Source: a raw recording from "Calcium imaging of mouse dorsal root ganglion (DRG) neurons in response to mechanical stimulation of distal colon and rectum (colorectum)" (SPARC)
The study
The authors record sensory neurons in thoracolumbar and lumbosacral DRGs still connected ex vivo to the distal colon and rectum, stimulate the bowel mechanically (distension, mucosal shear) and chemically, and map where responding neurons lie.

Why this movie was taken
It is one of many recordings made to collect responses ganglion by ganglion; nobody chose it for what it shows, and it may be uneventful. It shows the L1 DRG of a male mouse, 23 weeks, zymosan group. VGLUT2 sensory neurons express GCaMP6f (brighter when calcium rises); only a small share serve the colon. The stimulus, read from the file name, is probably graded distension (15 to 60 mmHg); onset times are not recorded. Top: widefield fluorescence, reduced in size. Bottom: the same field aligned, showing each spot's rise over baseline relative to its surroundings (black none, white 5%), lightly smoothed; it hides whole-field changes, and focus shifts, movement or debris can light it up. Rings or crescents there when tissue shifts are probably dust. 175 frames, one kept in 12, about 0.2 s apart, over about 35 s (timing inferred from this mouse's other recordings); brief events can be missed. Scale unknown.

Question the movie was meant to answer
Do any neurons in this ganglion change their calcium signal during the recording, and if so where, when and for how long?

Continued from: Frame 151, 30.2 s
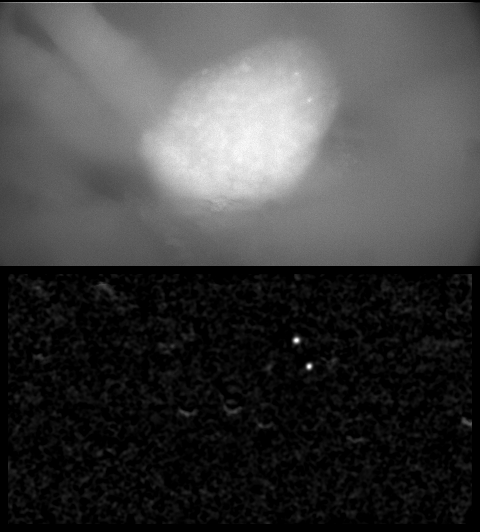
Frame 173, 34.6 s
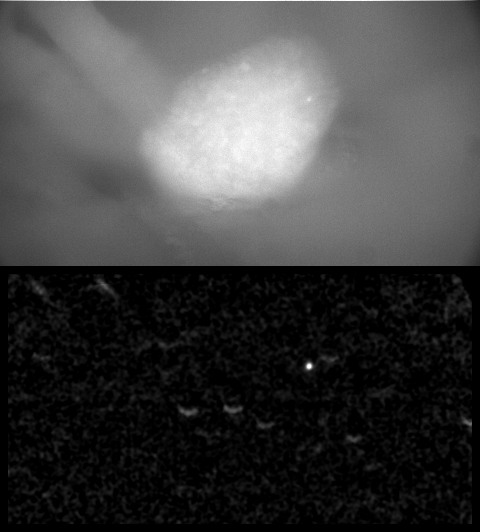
The two neighbouring neurons, on the side away from the trunk, both slow their firing, then part: the one nearer the upper margin falls silent while the third neuron recovers. Calcium in the first declines through 31.0 and 31.6 s and is nearly lost by 32.4 s, a gradual fall, with a time constant of about 1.2 s, that suits GCaMP6f decay. Its response lasted about 2-3 s including that decay, so the spiking itself was probably a burst of about a second. The third neuron falls to less than half by 31.4 s but is never lost; it partly recovers at 32.0 s, dips again at 32.4 s, climbs by 33.2 s, eases slightly and is strong again at 34.6 s, so its firing is modulated rather than steady.

The joint dimming could reflect falling shared drive, coincidence or, less probably, a focus change. The dust crescents stay nearly constant during the later recovery, which favours renewed calcium entry over movement or a particle. With the tissue at rest and bowel pressure probably low, the third neuron's recovery looks like spontaneous discharge.

The lower-margin neuron remains silent. As the recording nears its end, activity is limited to a few staggered cells.

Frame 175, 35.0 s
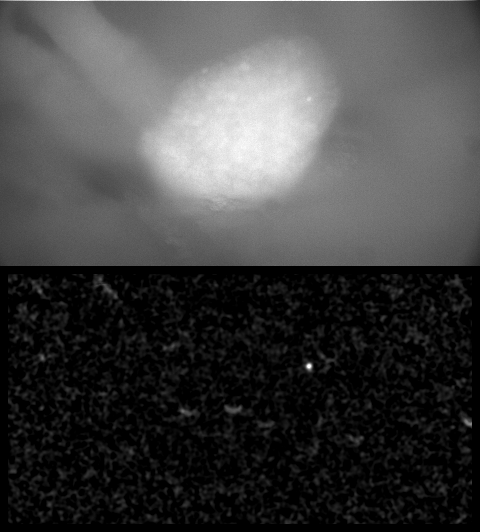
The third neuron, on the side of the ganglion away from the trunk, is probably still firing when the recording ends. Its calcium signal stays compact and nearly level from 34.6 to 35.0 s, with its fleck still visible in the fluorescence image, even as the dust crescents weaken at 35.0 s. Its signal has stayed above baseline for over 12 s, with partial dips around 31.4 and 32.4 s, so repeated spiking probably keeps replacing the calcium that is cleared. The end of this response is not captured.

The second neuron and the lower-margin one remain silent. Background grain rises in the last frame, so the new speck well outside the ganglion is not a response.

Overall, four neurons changed their calcium: one bursting early, two neighbours active mostly later, and a dimmer fourth active near 1 s and 25 s; two weaker spots nearer the trunk may be others. The tissue was displaced four times, by growing amounts, for about 4.6 s each, which probably marks the pressure steps. No cell followed those steps: firing began before, between and after them. Spontaneous or ongoing discharge is therefore the better explanation, although some modulation by distension cannot be excluded.

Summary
Sensory neurons in the L1 ganglion carry signals from peripheral tissues, including the colon, to the spinal cord. Spikes reaching the cell body open calcium channels, and GCaMP6f brightens until pumps and buffers clear the calcium, here with a time constant of about 1 s. Most of the ganglion showed no detectable local rise, while a few single neurons fired at staggered times. A neuron near the lower margin fired in overlapping bursts from about 3 to 13 s, with low points near 8 and 11.4 s, then stayed silent. On the side away from the trunk, a second neuron fired weakly at 2.2 s and 12.3-13.7 s, strongly from about 19.5 to 24 s, and again at 29.4-30.2 s, fading by 32.4 s. Its neighbour, the third, rose from 22.7 s, dimmed around 31-32 s and was still active at 35.0 s. A dimmer fourth, lower on that side, was active near 1 s and at about 24-26 s. Two weaker spots nearer the trunk flickered before about 12 s. Meanwhile the tissue was displaced four times, each further than the last, at about 5.2-9.7, 11.7-16.1, 18.1-22.7 and 24.5-29.0 s. This probably marks the distension steps, applied for 5 s at 15 to 60 mmHg in the same kind of preparation (PMC6513768), as the bowel tugs its nerve.

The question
Yes: four neurons changed their calcium signal, and two weaker sites probably did. The 5.8 s frame shows the lower-margin cell, 2.2 and 21.5 s the second, 27.0 and 35.0 s the third, and 1.2 and 25.2 s the fourth. All stay in place while dust crescents change, and each site also lights up in at least one other recording of this ganglion, which makes particles or focus unlikely. None follows the displacements: the lower-margin cell starts before the first, the second starts over 1 s into the third and is silent in the fourth, and the third starts between steps and outlasts the last. In two other distension recordings with the same staircase these cells fire at different times or not at all, and the second and fourth also fire in a mucosal shear recording, where no staircase occurs. The activity therefore looks mainly spontaneous; the movie shows no clear distension response, but pressure itself was not recorded and weak modulation remains possible.

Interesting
1. The lower-margin neuron bursts for about 10 s, then goes quiet. Its strongest rise overlaps the first displacement, but it began 2 s earlier. In one other distension recording it also fires around the first step; in two it is silent. This could be intrinsic bursting or an ending excited by colonic contractions. I am fairly sure of the pattern, not of its cause. In paw inflammation, lidocaine on the nerve silenced such discharge (PMC11017743); blocking the nerve between gut and ganglion here, with pressure recorded, would show whether it arises in the bowel.

2. The second neuron is silent throughout the largest displacement and resumes as it ends. Its decline began before the shift, and overall image contrast fell only about a tenth, so lost focus is unlikely. Strong distension might suppress this cell, or the gap may be chance. My confidence is low; repeated steps at one pressure would test it.

3. The two neighbours overlap twice and dim together near 31 s, yet each also fires alone. They might share a receptive field or be coupled: after colonic inflammation in mice, gap-junction coupling rises among satellite glia and, less often, between neurons (PMC4602093). My confidence is low, since chance could explain it. Repeated trials, local probing of the colon and gap-junction blockers would help.

